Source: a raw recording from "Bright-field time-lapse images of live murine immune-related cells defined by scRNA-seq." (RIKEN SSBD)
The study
Single live mouse cells were filmed without labels, then isolated by an automated cell picker and profiled by single-cell RNA sequencing, which gave each cell its type. One set covers three cell lines (T cell, leukemia, hematopoietic progenitor); the other covers primary CD4+ T, CD8+ T and B cells from blood.

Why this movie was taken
It is one of many recordings pairing a cell's appearance over time with its sequenced type. This cell was assigned to the leukemia line; the lines were apparently imaged as a mixture (inferred from the file name). Single panel, greyscale bright field, one focal plane, 20x objective, inverted microscope. Brightness is optical contrast and depends on focus, not a reporter. 30 frames, 1 min apart, 0 to 29 min. The field is 32 x 32 µm, enlarged 4x from 100 x 100 px (0.08 µm per pixel as shown), with fixed contrast and no frames dropped or averaged. The crop appears re-centred on the cell in each frame, so travel across the dish cannot be read. Any other cell in view is of unknown type. No treatment or stimulus is recorded; medium, temperature and substrate are unknown.

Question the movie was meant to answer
What do the shape, outline and internal texture of a cell of this line look like over half an hour, and do they change?

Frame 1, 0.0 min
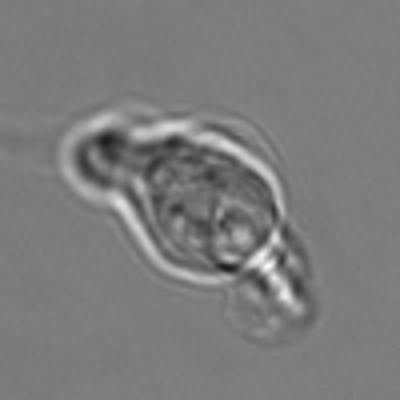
This is a single live mouse leukemia-line cell, a blood-lineage cell with a large nucleus, a thin shell of cytoplasm and a contractile actin–myosin cortex beneath its membrane. In other motile leukocytes, actin polymerisation pushes out a thin front while myosin contracts the rear into a knob, the uropod. With no label or recorded stimulus, the movie asks how much shape and internal texture change over half an hour in a cell whose identity comes from later sequencing. Contrast reflects refraction and focus, not molecular amounts.

At the start the cell is not a resting sphere but strongly polarised, stretched to roughly 24 µm. The rounded body, about 10 µm across, holds a mottled interior that is probably mostly nucleus, with granules or vesicles around it. At one end the cytoplasm narrows into a thick, rounded knob; at the other, beyond a bright constriction or fold, it spreads into a thin, faint, ruffled sheet. I read the sheet as a probable leading protrusion and the knob as a probable uropod; a faint streak beyond the knob could be a trailing membrane tether. One frame cannot establish direction, and the sheet could instead be a bleb or attached fragment. The smooth, continuous outline suggests an intact cell.

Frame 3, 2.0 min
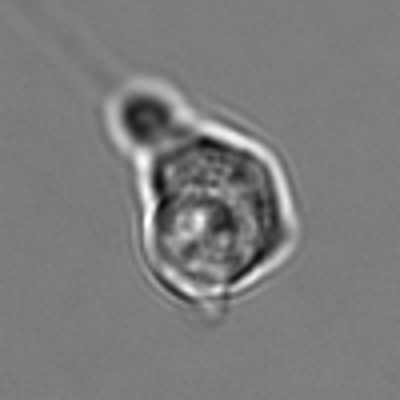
The cell is withdrawing its thin protrusion while keeping its polarity. Most of the sheet is gone within the first minute, leaving a narrow stub, and by 2 min only a small nub remains. Loss this fast would fit actin disassembly plus cortical contraction pulling membrane back, although part of the sheet may have folded under the body or left the focal plane. The progressive shortening makes a loosely attached fragment less likely.

The knob persists, becoming rounder with a tighter neck, probably through actomyosin contraction there. The faint streak still extends from its tip, which supports a trailing tether and uropod. It swings by 40° or more in the first minute, however, while the knob-to-body axis turns only about 10°. The strand therefore pivoted on the knob, as a loose or newly laid strand could, instead of turning rigidly with the cell.

The body has become angular, perhaps because its cortex is pulled taut between a few adhesion points. Inside, a rounded domain about 6 µm across now stands out, possibly a nuclear lobe or large vacuole; at 1 min the interior looked evenly granular, so cell rotation or focus could explain its appearance.

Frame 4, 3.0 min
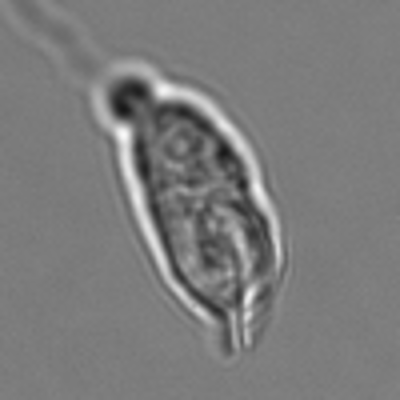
The cell has re-extended along its existing axis, reversing the withdrawal within a minute. Its body has stretched from about 13 to nearly 20 µm and narrowed, as expected if a roughly constant volume is squeezed lengthwise by its cortex. At the end opposite the knob, new thin flaps flank two fine parallel ridges, probably membrane folds or stiff actin-rich ribs in a renewed protrusion. Regrowth at the same end argues for a persistent front that cycles between retraction and extension, probably through actin polymerisation, though direction of travel remains unreadable.

The knob is smaller and sits closer to the body on a shorter neck, so some of its cytoplasm may have been drawn forward. The trailing streak remains attached but is now wavy, suggesting a flexible tether under less tension.

The large rounded domain is gone, making a stable vacuole less likely; lengthwise bands now run toward the ridges. The nucleus may have deformed or rotated, but focus could contribute.

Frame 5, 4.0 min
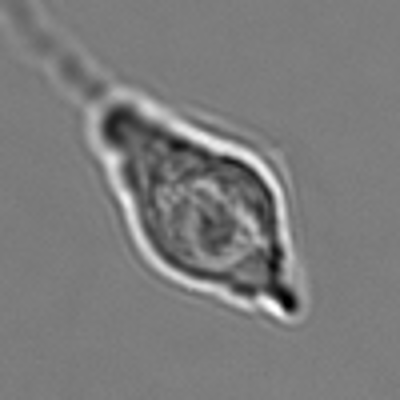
The cell is gathering its cytoplasm back into the middle: the elongated body shortens by about 4 µm and widens slightly, from about 10 to 11 µm, becoming a lemon shape tapered at both ends. The thin flaps and paired ridges at the probable front have gone, replaced by a compact, dense tip. This is the second withdrawal there in four minutes, which supports cycles of extension and retraction, probably through actin disassembly and cortical contraction. The flaps may instead have folded together or tilted out of focus.

At the other end, the knob's neck has opened into a broad taper, so the constriction has probably relaxed and its contents now join the body. The uropod, if it is one, is therefore a changeable shape on a persistent axis. The trailing tether remains attached but looks beaded, perhaps from small pockets of cytoplasm or membrane tension changes.

A rounded, mottled domain is again visible toward the front, probably the nucleus rounding up as lengthwise squeezing eases, though focus or rotation could also reveal it.

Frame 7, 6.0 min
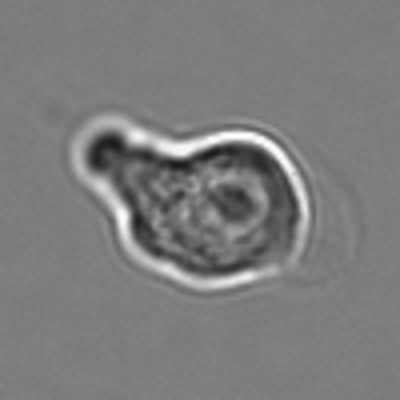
The cell has swapped its pointed front for a broad one. By 5 min the dense tip has given way to a blunt edge with a faint, thin sheet ahead of it, and by 6 min that sheet forms a smooth crescent reaching about 4 µm beyond the body. This is probably a flat lamellipodium spread by branched actin polymerisation. A diffraction fringe is less likely, since the crescent is wide and lies only at this end. This third extension supports a persistent front, although its facing has swung somewhat since 4 min.

At the opposite end, the knob rounds up and its neck tightens again by 5 min, then broadens slightly, consistent with fluctuating actomyosin tension in a uropod. The long tether disappears within a minute, leaving a faint spot that fades further; it may have broken, retracted or left focus.

Near the front, a rounded domain with a dark core about 3 µm across now stands out, possibly a nuclear lobe or nucleolus, though its changing appearance could reflect rotation or focus.

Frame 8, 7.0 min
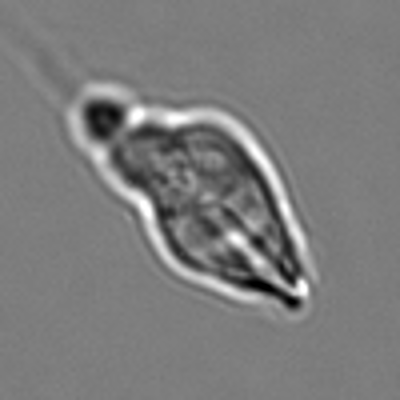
The cell has gathered its broad front into a point and turned its axis about 20°. Thick cytoplasm now reaches about 23–24 µm from the knob, up from roughly 19 µm, but the sheet's edge already lay at about 22–23 µm, so the cell has mostly filled or folded its existing front and not advanced much beyond it. The crescent sheet is gone, and a bright ridge edged by dark lines now runs from the tip into the body. The sheet has probably folded lengthwise as cortical contraction narrowed the front; similar ridges at 3 min also accompanied elongation. Alternatively, the cell rolled and shows the sheet edge-on.

At the other end, the knob is compact and its neck tighter, consistent with renewed actomyosin contraction. A straight tether again extends from it to the edge of the field. I earlier suggested it might have broken or retracted; leaving focus now looks likelier, though rapid regrowth is possible.

The dark-cored domain is no longer distinct, and the interior is divided into granular patches beside the ridge. The nucleus may have been squeezed or rotated, or the fold may hide it, so the core cannot be identified confidently as a nucleolus.

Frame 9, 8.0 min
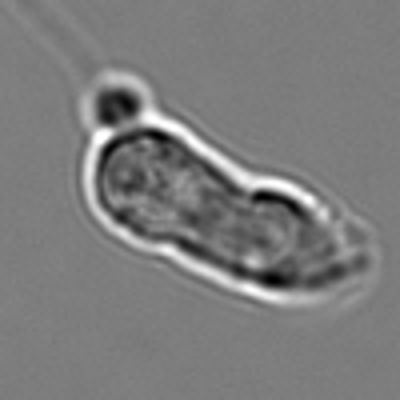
The cell has reopened its front and pushed forward again, stretching from knob to tip by about 2–3 µm while its body narrows slightly, from about 10.5 to 9.5 µm, as expected if cortical squeezing drives a near-constant volume lengthwise. The pointed tip and its bright ridge have given way within a minute to a rounded lobe edged by thin, faint ruffles, probably renewed actin polymerisation. This supports the ridge having been a temporary fold of the front, though a roll of the cell could also have removed it.

A shallow waist now separates this lobe from the rear body. It may be a local band of actomyosin contraction, or simply the base of the new lobe.

The knob is more sharply pinched off and sits to one side of the rounded rear. The body axis has turned by 20–25° while the tether keeps its direction, so the tether may be anchored beyond the field.

Granular texture is strongest in the rear body and smoother in the front lobe, perhaps because organelles lag behind, but no nuclear boundary is clear.

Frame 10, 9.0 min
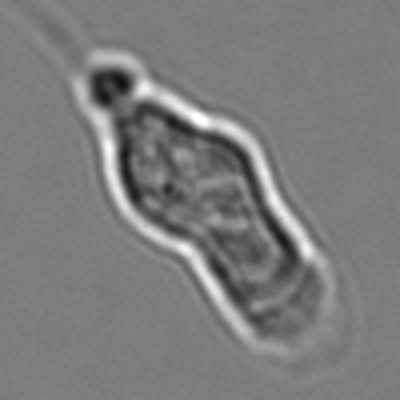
The cell has spread its front again and turned it farther: the knob-to-lobe axis has swung about 20°, while the tether keeps roughly its old direction. A smooth, faint crescent now reaches about 3 µm beyond a narrow front lobe, replacing the ruffled edge. This resembles the sheet at 6 min and is probably a lamellipodium driven by branched actin polymerisation, with uneven growth along the front steering the turn.

The rear body bulges to about 11 µm and steps down to a lobe roughly 8 µm wide. The nucleus and organelles may be held behind this narrowing while thinner cytoplasm advances, but the nuclear outline is not visible. A curved band across the lobe could mark the forward limit of the thicker cell body, or a membrane fold.

At the other end, the knob's neck has opened and the rear tapers into it, suggesting local cortical tension has eased or the forward-moving body is pulling on the knob. The latter would fit the tether anchoring the knob, but the anchor itself is not visible.

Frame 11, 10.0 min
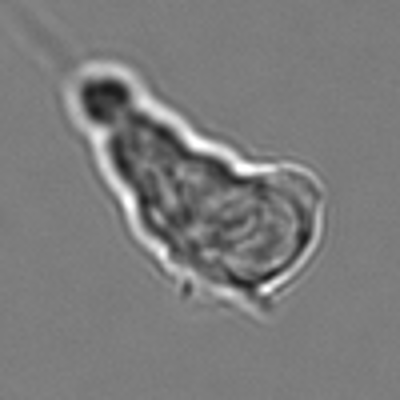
The cell has withdrawn its narrow front lobe and moved its bulk into a broad, rounded front about 10 µm wide. Knob to front now spans roughly 23 µm, down from about 27 µm (more with the sheet), and the axis has swung nearly 20° while the faint tether barely changes direction. The rear bulge seen at 9 min has become a slender taper, as expected if cortical contraction there squeezes the contents forward. Curved bands outline a domain about 6–7 µm across just behind the new front. This is probably the nucleus, having passed the earlier narrowing, although rotation or focus could have revealed it.

The crescent sheet is gone. A small pointed flap and a short flank spike are probably folded remnants of the old front or new ruffles. A thin, smooth cap bulges from the opposite side of the front, either a young lamellipodium or a bleb pushed out by internal pressure. The knob is slightly larger on a neck that is no tighter than before, so it may have taken in a little cytoplasm from the contracting rear.

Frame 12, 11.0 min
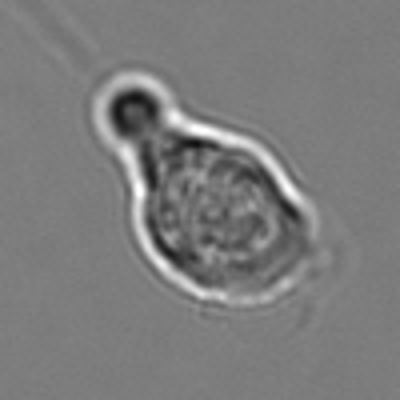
The cell is rounding up its body again: it shortens from about 23 to 21 µm while widening from about 10 to nearly 12 µm. The slender rear taper has refilled into an egg shape, so the squeeze I inferred there at 10 min has probably relaxed, letting contents spread back. The coarse curved bands inside have given way to a finely mottled, rounded region, probably nucleus with surrounding granules, though rotation or focus may contribute. A smoother zone about 2 µm deep lies ahead of it, as expected where a front's actin meshwork excludes organelles.

The thin cap, flap and spike are gone as distinct shapes. Very faint ruffles now reach about 3 µm beyond the front, suggesting a new, thin lamellipodium, or folded remnants of the old front.

The knob is rounder and still sharply necked, so contraction there seems to persist independently of the body. The body axis has swung about 10° into line with the tether, whose direction is almost unchanged.

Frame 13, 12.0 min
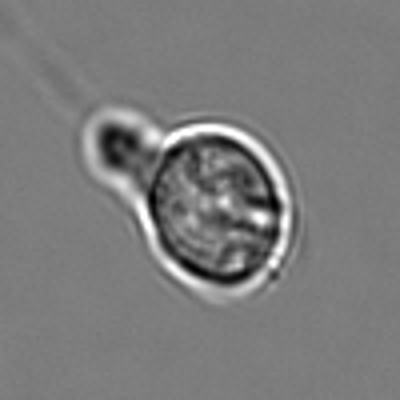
The cell has pulled in its front and rounded its body into a near-sphere, about 10 by 12 µm, with knob-to-front length falling from about 21 to 18 µm. The faint ruffles are gone except for a tiny nub at the front margin, so this is another withdrawal, probably through actin disassembly and cortical tension. A dark rim now encircles the body, even across the base of the neck, as expected if the body has become taller and steeper-sided, though a focus shift would also strengthen it.

The smooth front zone has given way to a bright streak flanked by dark bands. This is probably retracted membrane folded over or under the body, like the earlier ridges, though a vacuole is possible.

The knob persists but is less round. Its neck flares into the body, yet its narrowest point is about as tight as a minute ago, so contraction there seems to hold while the front retracts; the knob's blurred edge suggests it lies at a different height from the body. The knob-to-body axis swings by about 15°, while the tether keeps its direction, so polarity survives without a spread front.

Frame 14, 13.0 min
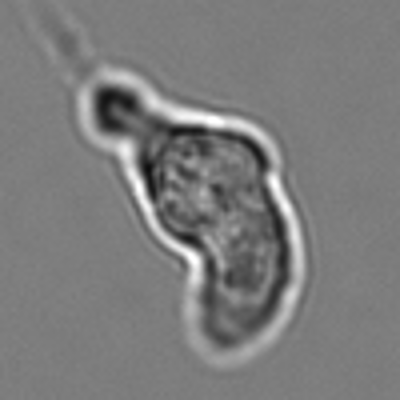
The cell ends its rounding by pushing out a thick, curved front lobe, lengthening from about 18 to 24 µm within a minute. The lobe is 6–8 µm wide, bends about 40° from the knob-to-body axis and emerges roughly beside the small nub left at 12 min, so that remnant may have marked where the front could restart. Cortical contraction probably drives cytoplasm forward while actin polymerisation extends the edge. A pressure-driven bleb is possible, but granules already fill much of the lobe, leaving only a smooth tip 2–4 µm deep.

Offset indentations on the two flanks mark the lobe's base, perhaps a contractile band. Behind them a rounded, mottled domain remains, probably nucleus not yet through.

The bright streak has vanished, favouring a membrane fold that opened to supply surface over a stable vacuole, though focus could hide it. The knob persists on a tapered neck. Its tether looks thicker, with a bead, and turns by only 5–6° although the knob-to-body axis swings back by nearly 15°, which still fits a strand held somewhere beyond the field.

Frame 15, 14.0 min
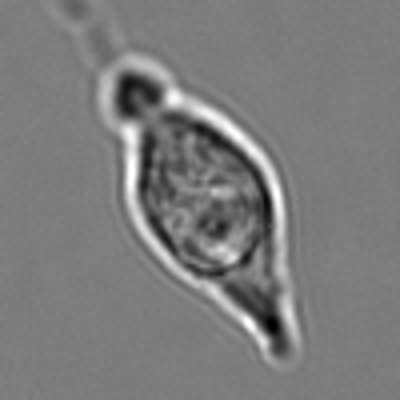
The cell has emptied and narrowed its thick front lobe instead of moving its bulk into it. In one minute the lobe becomes a tapered spike ending in a dense tip about 1–2 µm wide, although knob-to-tip length grows by 2–3 µm. Granules that filled the lobe are now behind a sharp, curved boundary, leaving smooth cytoplasm ahead. Cortical contraction probably squeezed the lobe's contents back. The tip may stay out because it adheres, or because the lobe folded lengthwise, as I inferred at 7 min.

The indentations at the lobe's base have gone, so any contractile band there was temporary. The 40° bend has mostly straightened, as expected if the cell is pulled taut between its two ends.

The curved boundary could be the front of the nucleus, and the dark spot inside it a nucleolus, but focus leaves both uncertain. The knob has drawn closer on a shorter, well-pinched neck, while its beaded tether keeps its direction.

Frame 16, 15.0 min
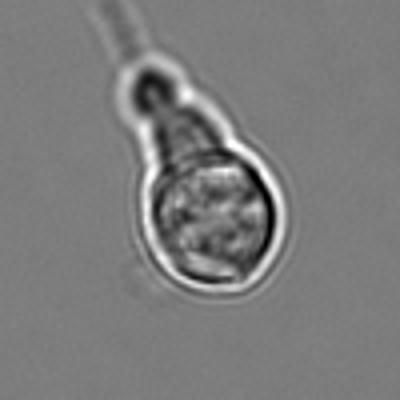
The cell has lost its front spike and rounded its bulk at the front, shortening from about 26 to 18 µm knob to front in one minute. The tip probably lost its grip, letting cortical tension draw it in. The body may also have advanced into it, but re-centring hides which end moved.

The rear has narrowed abruptly into a smoother cone about 4 µm long, with shoulders where it meets a near-circular body about 10 µm across. This resembles the rear taper at 10 min and suggests that local actomyosin contraction squeezed contents forward.

A sharp curved boundary now lies behind the body, whereas at 14 min one lay ahead of it. I suggested that was the nuclear front; it now looks more like the edge of the thick, nucleus-containing body wherever it meets a thinner extension. The dark spot has given way to coarse patches, weakening the nucleolus reading.

The knob persists, and its tether looks smoother and less beaded, having swung with the body axis by roughly 10°.

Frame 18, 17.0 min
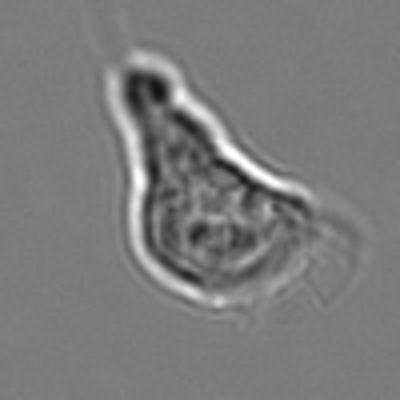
The cell is testing new fronts, abandoning one protrusion and spreading another on the opposite side within a minute. At 16 min the rear cone has refilled, the body has widened to about 12 µm, and small dense ruffles crowd one flank of the front. By 17 min that flank is smooth, while a thin, angular sheet reaches about 4 µm from the other side, stretching the cell to roughly 23 µm. Its fine lines suggest folds or actin-rich ribs in a lamellipodium. Competing sites of actin polymerisation would explain the switch, although body roll could shift a single sheet.

The rear narrows again as the new sheet spreads, from nearly 8 to under 6 µm within the minute, so contraction there has probably returned. The flank between knob and sheet has become concave, as expected if the cortex is pulled taut toward an adherent front. The knob merges into the rear on one side, so its own constriction has probably eased; its faint tether keeps its direction but probably lies out of focus.

A rounded domain near the front holds two dark patches, possibly nucleoli, though earlier dark spots proved short-lived.

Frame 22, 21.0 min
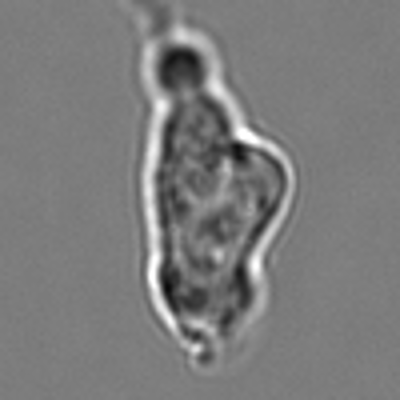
The cell carries its bulk forward, spreads a broad sheet, then stretches to about 26 µm. At 18 min the body bends toward the sheet; by 19 min it is a near-circle ahead of a slender rear. The rear, already narrow at 17 min, stays about 5 µm wide through 19 min, refills to nearly 8 µm by 20 min and narrows again by 21 min. The squeeze can therefore be held for minutes, which suggests sustained actomyosin contraction pushing contents forward, followed by brief release.

The sheet shifts around the front between 17 and 19 min, then wraps it as a crescent 3–5 µm deep at 20 min, probably a lamellipodium. Actin polymerisation may therefore travel along one front, a simpler reading than the competing sites I proposed at 17 min. At 18 min a rounded domain behind the sheet holds a dark core about 3 µm across, like that at 6 min, strengthening a nucleus with nucleolus.

By 21 min the front has narrowed, with a dense, probably folded tip and little sheet left. A granular bulge stays on the flank the sheet had covered, perhaps an abandoned front or displaced nucleus; a fresh bleb would usually be clearer. The knob is round and tightly necked again, and its tether looks thicker, possibly from focus.

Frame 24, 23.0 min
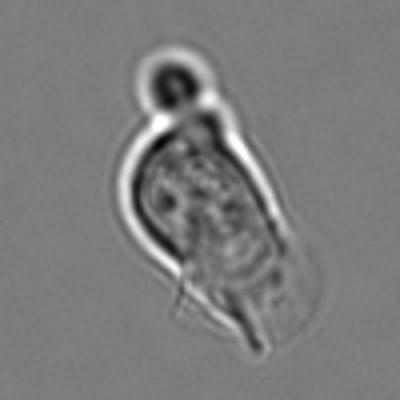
The cell squeezes its contents forward, then spreads a new sheet. By 22 min the flank bulge has merged into a rounded body about 11 µm wide, behind which the rear, already slender at 21 min, has lengthened into a collar about 5 µm wide. By 23 min the collar has largely refilled, leaving a shoulder on one flank. This narrowing thus lasts at least a minute and then releases, as the one before it did, which supports repeated actomyosin contraction in the rear. The bulge's rapid loss favours displaced cell contents over a lasting second front.

The dense front tip persists through 22 min, then a thin crescent 4–5 µm deep spreads beside it, with a straight, dark rod about 5 µm long along one margin. The sheet probably unfolded from that tip and grew by actin polymerisation, leaving the rod as a fold or actin-rich rib. Fine spikes on the nearby flank could be filopodia, retraction fibres or sheet remnants.

The front now faces farther toward the sheet. The knob stays tightly necked, but its tether fades from view; its changed, ring-like contrast makes a shift in height or focus as plausible as detachment.

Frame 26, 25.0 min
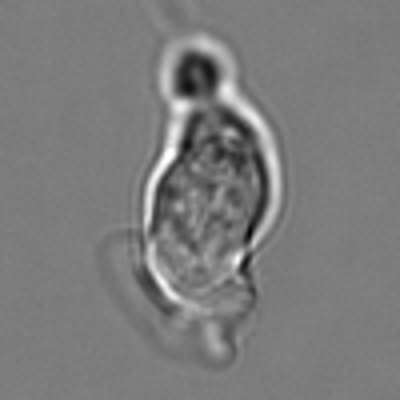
The cell withdraws its front, then protrudes again at two places. By 24 min the crescent sheet has gone, the rod has shrunk to short spikes and knob-to-front length has fallen from about 24 to 20 µm, probably through actin disassembly and cortical contraction. The opposite flank meanwhile bulges, with a smooth zone about 2 µm deep beside a rounded, mottled domain that is probably nucleus. By 25 min a thin sheet reaches 4–5 µm from that side. The smooth zone may therefore have been an early actin-rich front, although body roll could also move a sheet across.

At the old front, where only spikes stood at 24 min, a smooth, folded lobe about 4 µm long now projects, and it is this lobe that takes the cell back to about 24 µm. It may be surplus membrane refilling with cytoplasm, or a rival front. The rear forms a cone that widens steadily toward the bulk and changes little between 24 and 25 min. It is broader than the collar at 22 min, so strong contraction there is less evident.

The knob stays tightly necked. Its faint tether is visible again, so focus explains its loss at 23 min better than detachment.

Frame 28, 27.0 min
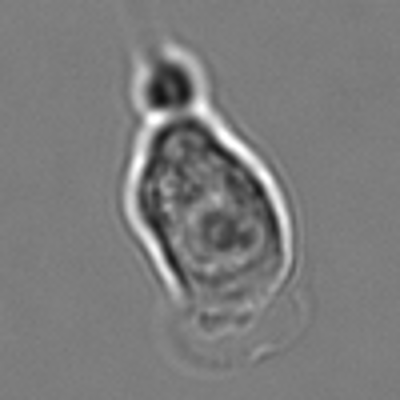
The cell moves its bulk into the newly chosen side, then swings back while keeping a sheet spread. By 26 min granular contents fill a bent lobe facing the 25 min sheet, and that sheet now wraps around the front as a crescent 3–5 µm deep. By 27 min the bend has straightened into one body about 11 µm wide, the knob-to-front axis has swung 20–25° the other way, and the sheet extends toward the opposite flank. One front whose actin polymerisation shifts sideways would explain this, though body roll could contribute. The folded lobe is gone by 26 min, so its membrane may have been absorbed into the sheet.

Knob-to-front length stays near 24 µm, so this is steering rather than another withdrawal. The rear cone hardly changes width, so no new squeeze accompanies the turn, while the knob stays tightly necked with its tether attached.

A rounded domain about 6 µm across with a dark core reappears behind the front, resembling those at 6 and 18 min. Its return makes nucleus and nucleolus more plausible, but focus still limits this.

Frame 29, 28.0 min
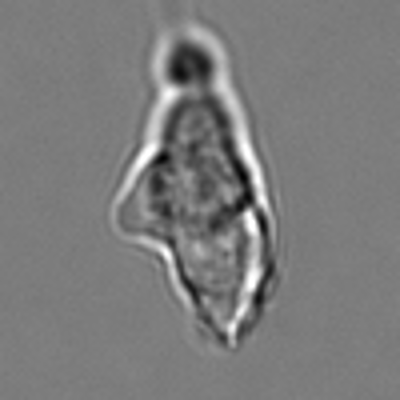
The cell folds up its broad front and pushes out a separate flap from one flank, about 10 µm behind the tip. The crescent sheet has gone and the front has narrowed to a point about 8 µm wide at its base, with a bright, dark-edged ridge along one margin. As at 7 min, the sheet has probably folded lengthwise as the cortex contracted, because knob-to-front length stays near 25 µm.

The flap is triangular, smooth and 3–4 µm deep, with granules stopping at its base. It is probably a young actin-driven front, though its sharp edge also fits a pressure-driven bleb. Because it is clearly apart from the tip, competing protrusion sites now look more likely than the single shifting front I favoured at 21 and 27 min.

The rear has narrowed into a cone, consistent with renewed contraction there, while the knob and faint tether persist. The dark-cored domain is no longer distinct; a dark oblique band at the base of the front lobe may be the fold's edge, and focus or deformation could hide the nucleus.

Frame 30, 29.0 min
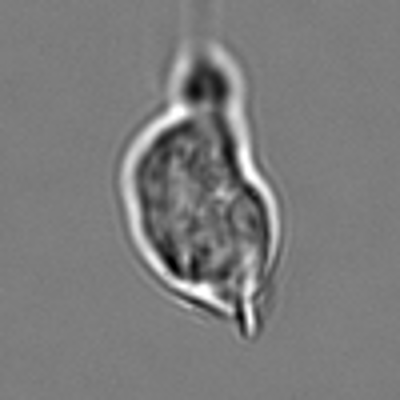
The cell pulls in its pointed front and gathers its contents into one compact body, shortening from about 24 to 22 µm while its granular bulk widens from about 8 to 10–11 µm. The ridge has shrunk to a rod about 3–4 µm long, tipped by a short spike. This fits a folded front drawn back by cortical tension, probably with actin disassembly, as at 24 min.

The flank flap is gone and granules now fill a smooth, convex bulge there, so cytoplasm probably moved into it as the front emptied, though the flap may have retracted first. It did not become a lasting second front. The rear cone has refilled, suggesting its contraction has eased. On the other flank, a ring about 3 µm across could be a vacuole or fold.

The knob, tapering into its tether, has outlasted every front. The tether has turned by 10–15° in this minute, about as much as the cell's bulk, so it does not look held in a fixed direction here. Over half an hour, this cell's outline and texture changed within minutes, while its knob-to-front polarity persisted.

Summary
This leukemia-line cell behaves like a motile, polarised leukocyte: an unstable front is probably extended by actin polymerisation, while cortical actomyosin tension draws it back and squeezes contents along a persistent but slowly turning axis. Thin sheets extended and withdrew repeatedly. One was lost by 2 min, another spread at 6 min and folded into a ridged point at 7 min, and the body was nearly round at 12 min. A thick lobe then grew within a minute and became a spike by 14 min. The rear narrowed to about 5–6 µm at 10, 15, 17–19, 21–22 and 28 min, refilling between, which suggests recurrent and sometimes held rear contraction. Fronts moved between flanks at 17 and 23–27 min, and a separate flap appeared at 28 min. Knob-to-front length ranged from about 18 to 27 µm, or nearly 30 µm with the thin sheet at 9 min. The knob, a probable uropod, and its tether stayed at one end, although the tether was sometimes faint. By 29 min the front was again withdrawing. Re-centring hides whether the cell travelled.

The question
The movie answers this clearly for outline and partly for texture. The cell is elongated, with a rounded knob, a granular body and a changeable thin front, and its outline changes within a minute: sheet at 0 min, point at 7, near-sphere at 12, flank bulge at 21, compact body with a rod at 29. The knob and polarity persist. Texture also changes, from fine mottling to bands, ridges and rounded domains, but focus, rotation and folding could cause much of this. A rounded domain with a dark core about 3 µm across recurs behind the front at 6, 18 and 27 min and is the best candidate for nucleus and nucleolus, without proof. This behaviour is not the rule for the line. Of three other cells of the same line, one stays nearly spherical with short, brief protrusions, one is rounded throughout, and one is polarised with a changing thin front but a blunt rear without knob or tether. Shape alone therefore does not define the type.

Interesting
1. The tether swung by roughly 85–95° from 0 to 29 min, about half of it in the first minute. From 1 to 12 min it held within several degrees while the body axis wandered by 20–25°, as an anchored membrane strand would; from 12 min on it turned by about 40° broadly with the body. It may be an adherent trail recording a curved path, or a strand later dragged along. Confidence is low; uncropped movies with a membrane dye would show whether its far end stays fixed.

2. Rear narrowing recurred at irregular intervals of about 2–7 min and lasted from one to three frames, often with bulk rounding forward. In T cells crossing endothelium, myosin IIA gathers at the rear and helps squeeze the nucleus through (PMC3777879); a similar contraction could act here, though no barrier is visible. The narrowing is clear, a regular rhythm is not. Faster imaging of labelled myosin and nucleus, with or without blebbistatin, would test this.

3. Fronts often ended as ridges or rods (7, 23, 28–29 min), and some ridges vanished as new lobes appeared. Folded membrane may store surface for the next protrusion. Confidence is moderate for folding, low for reuse; three-dimensional imaging of membrane and F-actin would separate folds from actin ribs.

